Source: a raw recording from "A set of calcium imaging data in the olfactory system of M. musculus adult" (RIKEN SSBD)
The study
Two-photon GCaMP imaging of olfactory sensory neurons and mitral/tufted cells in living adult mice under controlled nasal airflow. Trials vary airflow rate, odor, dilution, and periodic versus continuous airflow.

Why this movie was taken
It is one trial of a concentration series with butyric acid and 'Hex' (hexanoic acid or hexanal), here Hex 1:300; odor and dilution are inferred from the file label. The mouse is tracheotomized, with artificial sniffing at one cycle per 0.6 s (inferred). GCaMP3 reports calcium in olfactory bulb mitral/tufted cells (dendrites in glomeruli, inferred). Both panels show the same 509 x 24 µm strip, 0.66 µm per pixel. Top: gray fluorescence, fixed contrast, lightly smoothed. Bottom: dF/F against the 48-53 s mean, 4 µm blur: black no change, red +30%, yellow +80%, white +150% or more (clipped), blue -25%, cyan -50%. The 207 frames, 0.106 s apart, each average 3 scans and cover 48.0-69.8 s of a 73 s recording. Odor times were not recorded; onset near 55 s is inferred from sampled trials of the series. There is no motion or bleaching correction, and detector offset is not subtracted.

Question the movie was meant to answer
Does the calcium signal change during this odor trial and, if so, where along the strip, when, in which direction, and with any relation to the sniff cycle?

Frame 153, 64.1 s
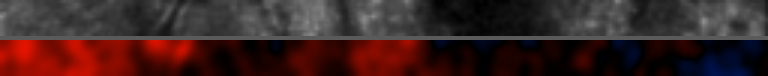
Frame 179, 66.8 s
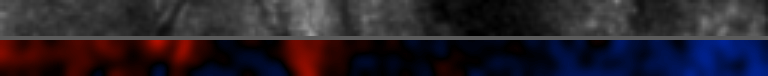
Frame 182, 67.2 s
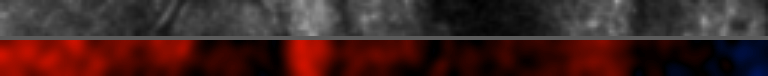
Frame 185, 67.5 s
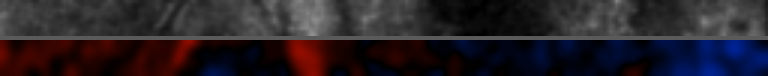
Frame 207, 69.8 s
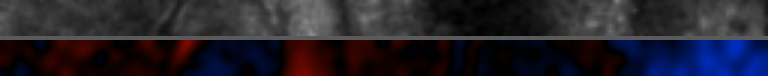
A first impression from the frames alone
A delayed second wave of sniff-paced excitation in the two responding territories, with their ranking reversed. Seen: the left end is near baseline at 62.3 s and the territory left of centre is below baseline until about 63.3 s. Both then pulse with each sniff at growing size up to about 65.4 s (around +30%) and shrink slowly. The wave builds over several sniffs after a silent interval, so simple decay of the first response does not describe it. The territory left of centre, which adapted fastest during the odor, keeps the larger pulses late (about +25% against +14% near 67.9 s). Known: receptor adaptation, odor sorption to nasal mucus and slow inhibition can all outlast a stimulus. Inference: odor desorbing from mucosa or tubing as receptors recover, or airflow drive amplified after adaptation, could produce the build-up. Distinct receptor recovery times could reverse the ranking.

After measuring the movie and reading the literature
Sniff rhythm rebounds about two seconds after odor
In one trial in one mouse, two spots in the brain's smell centre that had gone quiet as an odor ended began, about two seconds later, to pulse with each artificial sniff more strongly than before the odor, at nearly their clean-air timing; only one of the two did so again at a lower dose, and more weakly.

The cause could not be tested: there is no odor-free trial, odor measurement, axon imaging or second trial at this dose, and all data come from one mouse.

What is seen. Before odor, both territories pulse with the 0.6 s artificial sniff. During the inferred odor period the left end (L) and the territory left of centre (G2) are strongly excited. By about 62 s both have nearly lost their pulses (0.12x and 0.08x of clean air), and G2 lies below baseline. Pulses then return: L peaks at 2.8x at 65 s and fades; G2 stays near 1.6x. All 42 overlapping three-cycle windows after 63.7 s exceed every pre-odor window, in 2 of 2 territories. Divided by the raised mean signal the gain shrinks to 1.59x in L and 1.30x in G2. The ranking reversal holds for level; late pulse size is equal in absolute terms.

Could processing have made it? Averaging three scans gives about 5.7 frames per sniff, which blunts pulses but cannot create a delayed wave. The 48-53 s baseline only sets the scale. The 48.0-69.8 s excerpt does limit the null: earlier spontaneous waves and later recovery are unseen. Lateral motion, clipping and repeated frames do not explain it; axial motion was not measured.

Timing. Odor moves L's pulses about 78 degrees earlier and G2's about 58 later. In the wave, 16 of 16 overlapping windows lie nearer the clean-air phase. Against other territories as clocks, L is shifted 2 degrees (-4 to 6) and G2 16 (6 to 26), within G2's own pre-odor variation. This favours a returning airflow rhythm (about 50%) over residual odor (30%).

Against it. At Hex 1:2700, G2 repeats in level and delay, but its normalised gain is 1.14x (15 of 42 windows), and L does not repeat (0 of 42). With butyric acid G2 shows no wave, and L's late wave has a third phase (3 of 8 windows nearer clean air): 1 of 4 waves contradicts the phase claim. L's phase drifts later with dilution, and G2's added component leans towards odor phase. Suppressed territories M and R1 show a brief earlier gain, so rebound is not confined to excited glomeruli.

In print. The nearest paper opened reports offset responses and rebound after inhibition in juxtaglomerular neurons (PMC3578271); clean-air drive is known (PMC13116878; PMC3027679). What may be new is the delayed wave at clean-air phase in odor-excited glomeruli. The probable source paper and the recalled odor-afterimage paper could not be read, so novelty is uncertain.

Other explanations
1. Residual odor from mucosa or tubing acting on recovering receptors (about 30%; the first reader's leading idea). For: gradual build-up; L wave at the higher hexanoic/hexanal dose only; G2 slightly late; in the butyric acid trial R stays excited after about 62 s at -60 to -100 deg, so lingering odor is possible, and L's late wave there is not at clean-air phase. Against: L pulses at clean-air phase, not -78 deg; G2 wave not larger in proportion to dose.
2. Bulb-circuit release (inhibition lifting) is a possible site for the best explanation, not an exclusive rival: M and R1 rebound at about 61.7 s, two seconds before G2. Neither site was tested.
3. Spontaneous slow fluctuation (about 10%). For: one trial per dose; LC has spontaneous events before odor; only 7 s of pre-odor baseline per trial is available. Against: G2's rise comes at a similar time in two trials (63.7 and 64.3 s).
4. Second odor delivery, valve or flow change (about 6%). No protocol text to exclude it. Against: gain localised in the strip scan at 63.7-66.7 s, and phase unlike the odor response.
5. Focus, motion, bleaching or saturation (about 4%). Against: checks. Axial motion was not measured.

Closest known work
Nearest opened: PMC3578271, mouse juxtaglomerular neurons with OFF responses at odor offset, and inhibited cells that rebound in 4 of 7. Same: excitation after offset, glomerular layer. Differs: interneurons; rebound follows offset or inhibition directly. Left as new: a wave delayed about 2 s, in glomeruli excited by the odor, at near clean-air sniff phase (2 territories in one trial, 1 of 2 at a second dose).
PMC13116878 (opened): basal glomerular activity partly airflow-driven. Same: clean-air drive differing by glomerulus. Differs: passages read show no post-odor gain.
PMC3027679 (opened): rat mitral/tufted firing locked to clean nasal airflow; no post-odor gain in the passages read.
PMC8059884 (opened): facilitating, adapting and biphasic inhalation-linked glutamate input, hexanoic acid included; during odor.
PMC4585128 (opened): habituation after 30 s odor, mostly peripheral, recovering over minutes; opposite sign.
PMC6597857, PMC8127944, PMC5179112 (opened): inhalation-linked dynamics; rebound cited (28); inhibition shifts phase in a model (33).
PMC8474650, PMC4219419, PMC7335155 (opened): no passages matching my offset or rebound terms.
Patterson, Lagier and Carleton 2013 PNAS (odor afterimage): from memory; a guessed id did not open. A lead only, possibly the closest.

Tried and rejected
Simple decay of the first response: rejected, pulses fall to about 0.1x and then rise above baseline. Global change of airflow: not supported at 63.7-66.7 s by the strip scan. First registration script failed, replaced by a column cross-correlation. Wrong sniff period: a 0.0015 s error moves late phases by 15-30 deg, so phases were taken relative to R, R1 and M. Gray-panel dF/F as absolute amplitude: rejected. My first wording that G2 repeats 'almost exactly' at 1:2700: withdrawn, its level and delay repeat but its pulse gain is weak. My first wording 'glomerulus-specific': withdrawn, because M and R1 also show a brief early gain.

